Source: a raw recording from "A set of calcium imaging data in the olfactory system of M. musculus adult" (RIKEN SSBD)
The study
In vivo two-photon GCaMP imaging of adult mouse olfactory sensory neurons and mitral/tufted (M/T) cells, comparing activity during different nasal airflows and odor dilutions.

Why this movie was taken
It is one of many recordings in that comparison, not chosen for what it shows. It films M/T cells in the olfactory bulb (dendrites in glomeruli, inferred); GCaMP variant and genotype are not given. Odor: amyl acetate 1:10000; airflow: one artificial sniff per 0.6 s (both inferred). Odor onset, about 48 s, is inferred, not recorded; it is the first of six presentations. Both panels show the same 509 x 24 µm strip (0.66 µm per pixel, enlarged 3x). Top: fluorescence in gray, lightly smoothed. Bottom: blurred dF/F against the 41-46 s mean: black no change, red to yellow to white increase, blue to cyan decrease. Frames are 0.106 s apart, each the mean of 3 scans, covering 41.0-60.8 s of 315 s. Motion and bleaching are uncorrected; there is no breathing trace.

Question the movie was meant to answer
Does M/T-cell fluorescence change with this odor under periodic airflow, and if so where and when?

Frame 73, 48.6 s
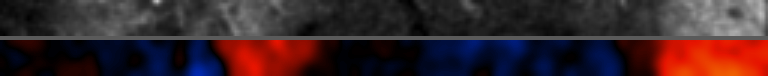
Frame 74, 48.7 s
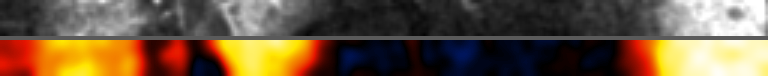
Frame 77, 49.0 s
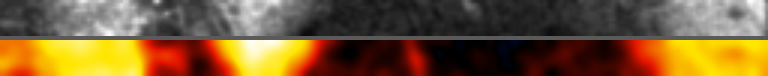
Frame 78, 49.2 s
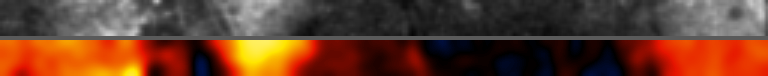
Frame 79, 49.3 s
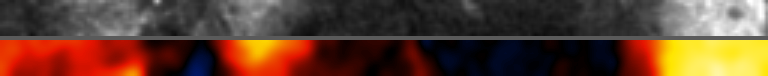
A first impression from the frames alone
Three neighbouring M/T territories follow the second odor pulse very differently: full repeat, weak repeat, shoulder only. Seen: the dark-spot territory produces two bursts of nearly the same height and shape, six frames apart (frames 73-78 and 79-84). The late starter rebounds only weakly near frame 81. The middle territory only slows its decline and is still raised at 50.0 s, when the other two are at or below baseline. Known: glomeruli differ in receptor affinity, adaptation and local inhibition. Inference: each glomerulus may filter repeated pulses with its own strength of depression, from sensory adaptation, presynaptic inhibition or feedback inhibition, so the relative pattern across glomeruli changes from sniff 1 to sniff 2. Slow GCaMP decay alone cannot explain it, because the late starter decays about as far as the dark-spot territory between pulses yet does not refire fully.

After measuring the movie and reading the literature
Neighbouring smell relay stations refire very differently
In one odor presentation, one of three neighbouring patches of a mouse's smell centre fired a second burst as strong as its first while the other two managed under half, but in the matching steady-airflow recording only one of those two was still weak.

What could not be tested comes first: the other five presentations, an odor trace and the sensory input were unavailable, so this is one presentation per airflow in one field, and every cause below is inferred.

In the olfactory bulb each glomerulus collects input from one receptor type, and mitral and tufted dendrites relay it. Three glomerulus-like territories answer amyl acetate with two bursts about 0.6 s apart. The first reader saw them correctly: the dark-spot territory refires equally (1.02), while 2 of 3 refire at 0.42, and the middle barely re-rises and is still raised at frame 86. Sub-blocks agree, resampled noise does not explain it, and never-clipped pixels give the same ratios. Three-scan averaging and smoothing affect all territories alike.

The three grades are not secure. Middle and late have the same peak ratio. After deconvolution with assumed decays, their drive ratios are similar (0.19-0.36 and 0.27-0.32), so the shoulder partly reflects the middle's slower decay. The dark-spot repeats 0.86-0.96 by summed drive but only 0.68-0.85 by peak drive. Slow decay alone still cannot produce a weak repeat.

The companion movie shows the same field under continuous airflow. Two bursts still occur, though the 1.67 Hz sniff ripple is gone. The middle is weak again (0.43) and the dark-spot strong (0.91), but the late starter is now nearly full (0.94; 0.93 in never-clipped pixels). So 2 of 3 territories keep their class; a fixed filter in every glomerulus is not supported, and airflow and trial variation cannot be separated. Nor can the bursts simply be called sniff 1 and sniff 2, because the odor may be pulsed.

My best explanation is glomerulus-specific adaptation of odor drive, modified by odor strength and airflow. Calcium in output cells cannot distinguish sensory adaptation, presynaptic inhibition and feedback inhibition. The idea is already known: PMC8059884 shows adapting, facilitating and suppressive changes over successive inhalations, differing among glomeruli, in both glutamate input and calcium. PMC3610170 models decline with sniff number. PMC4585128 is a contrast: long odor exposure produced fairly uniform habituation.

What remains is small. Intervals between bursts follow the same order (dark, late, middle) in 2 of 2 movies and survive added noise and shifted sampling. But by deconvolution dark and late overlap in one setting, and the middle's leading at burst 1 depends on movie and measure. Longer latency after adaptation would suffice. The source paper, by recollection Iwata and colleagues 2017, was not found; only the file name links these recordings to its Figure 7 or S7.

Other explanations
1. The second odor encounter delivers less odor (truncated last sniff), and sensitive glomeruli hold up while less sensitive ones drop. For: only two bursts occur; the late starter, which begins later, is the one that depends on the movie. Against: the middle starts about as early as the dark-spot (half-rise 73.51 v 73.39) yet is weak in 2 of 2 movies. About 20%; can combine with the best explanation.
2. Lateral inhibition of middle and late by other glomeruli. Untested; neither falls below baseline between bursts. About 10%.
3. Receptor or indicator ceiling makes the dark-spot look fully repeated. Display clipping is rejected by never-clipped pixels; in the continuous movie its peak is about half as high and the ratio still 0.91. Indicator ceiling not excluded. About 5%.
4. Single-trial chance, about 5% for the whole pattern but a real possibility for the late starter's change from 0.42 to 0.94: airflow and trial cannot be separated with one presentation each.
5. Slow decay alone. Blurring the dark-spot trace raises its ratio to 0.99-1.40, never to 0.42. Rejected as sole cause of weak repeats; it does contribute to the middle's shoulder.
6. Motion, sniff ripple, spliced frames. Rejected.

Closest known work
Nearest: PMC8059884 (opened, passages). iGluSnFR and calcium imaging of M/T dendrites, 2 Hz inhalation; successive inhalations give facilitating, adapting and suppressive responses that differ between glomeruli for the same odor and with concentration; relative glomerular pattern changes over inhalations; input and calcium indices correlate r = 0.87. Same: the core claim. Differs: compares the first with the second-to-last inhalation, averages trials, no periodic against continuous airflow. Left as new: only the burst-interval differences in novel_case.
PMC3610170 (opened, passages): M/T calcium response amplitude by sniff number, with a fitted decay. Not a contrast of three neighbours.
PMC6397952 (opened, passages): M/T responses across consecutive sniffs; history-dependent adaptation proposed. Concentration steps.
PMC4585128 (opened, passages): after 30 s odor, habituation relatively uniform across glomeruli and mostly peripheral; a counter-example to heterogeneous depression at a longer timescale.
PMC6597857 (opened, passages): single artificial inhalations at 0.25 Hz, chosen to minimise adaptation. PMC8127944 (opened, passages): glomerular M/T tracking of plumes. Abstract only: PMC9145232, PMC8578712, PMC3027679, PMC4672005.

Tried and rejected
Display clipping (never-clipped pixels, both movies); detector offset (ratios unchanged); motion and identical frames; sniff ripple (non-responding strip, real-noise resampling); uneven regions inside a territory (sub-blocks); sampling phase at 0.106 s (only interpolated, since raw scans are not available); slow decay as sole cause. A fixed filter per glomerulus as a general rule fails in 1 of 3 territories. The far-left edge and x 150-175, not counted as independent territories, have periodic ratios of 0.66 and 0.59 and continuous ratios of 1.02 and 0.95, moving like the late starter. Decay constants are assumed because the GCaMP variant is not recorded. Processing: each frame is the mean of 3 scans, lightly smoothed, 8-bit with fixed contrast, and the excerpt covers 1 of 6 presentations. Averaging and smoothing act on all territories alike and cannot create opposite ratios; averaging limits timing, and the excerpt prevents a test of stability. Out-of-focus signal mixing between layers is not excluded.

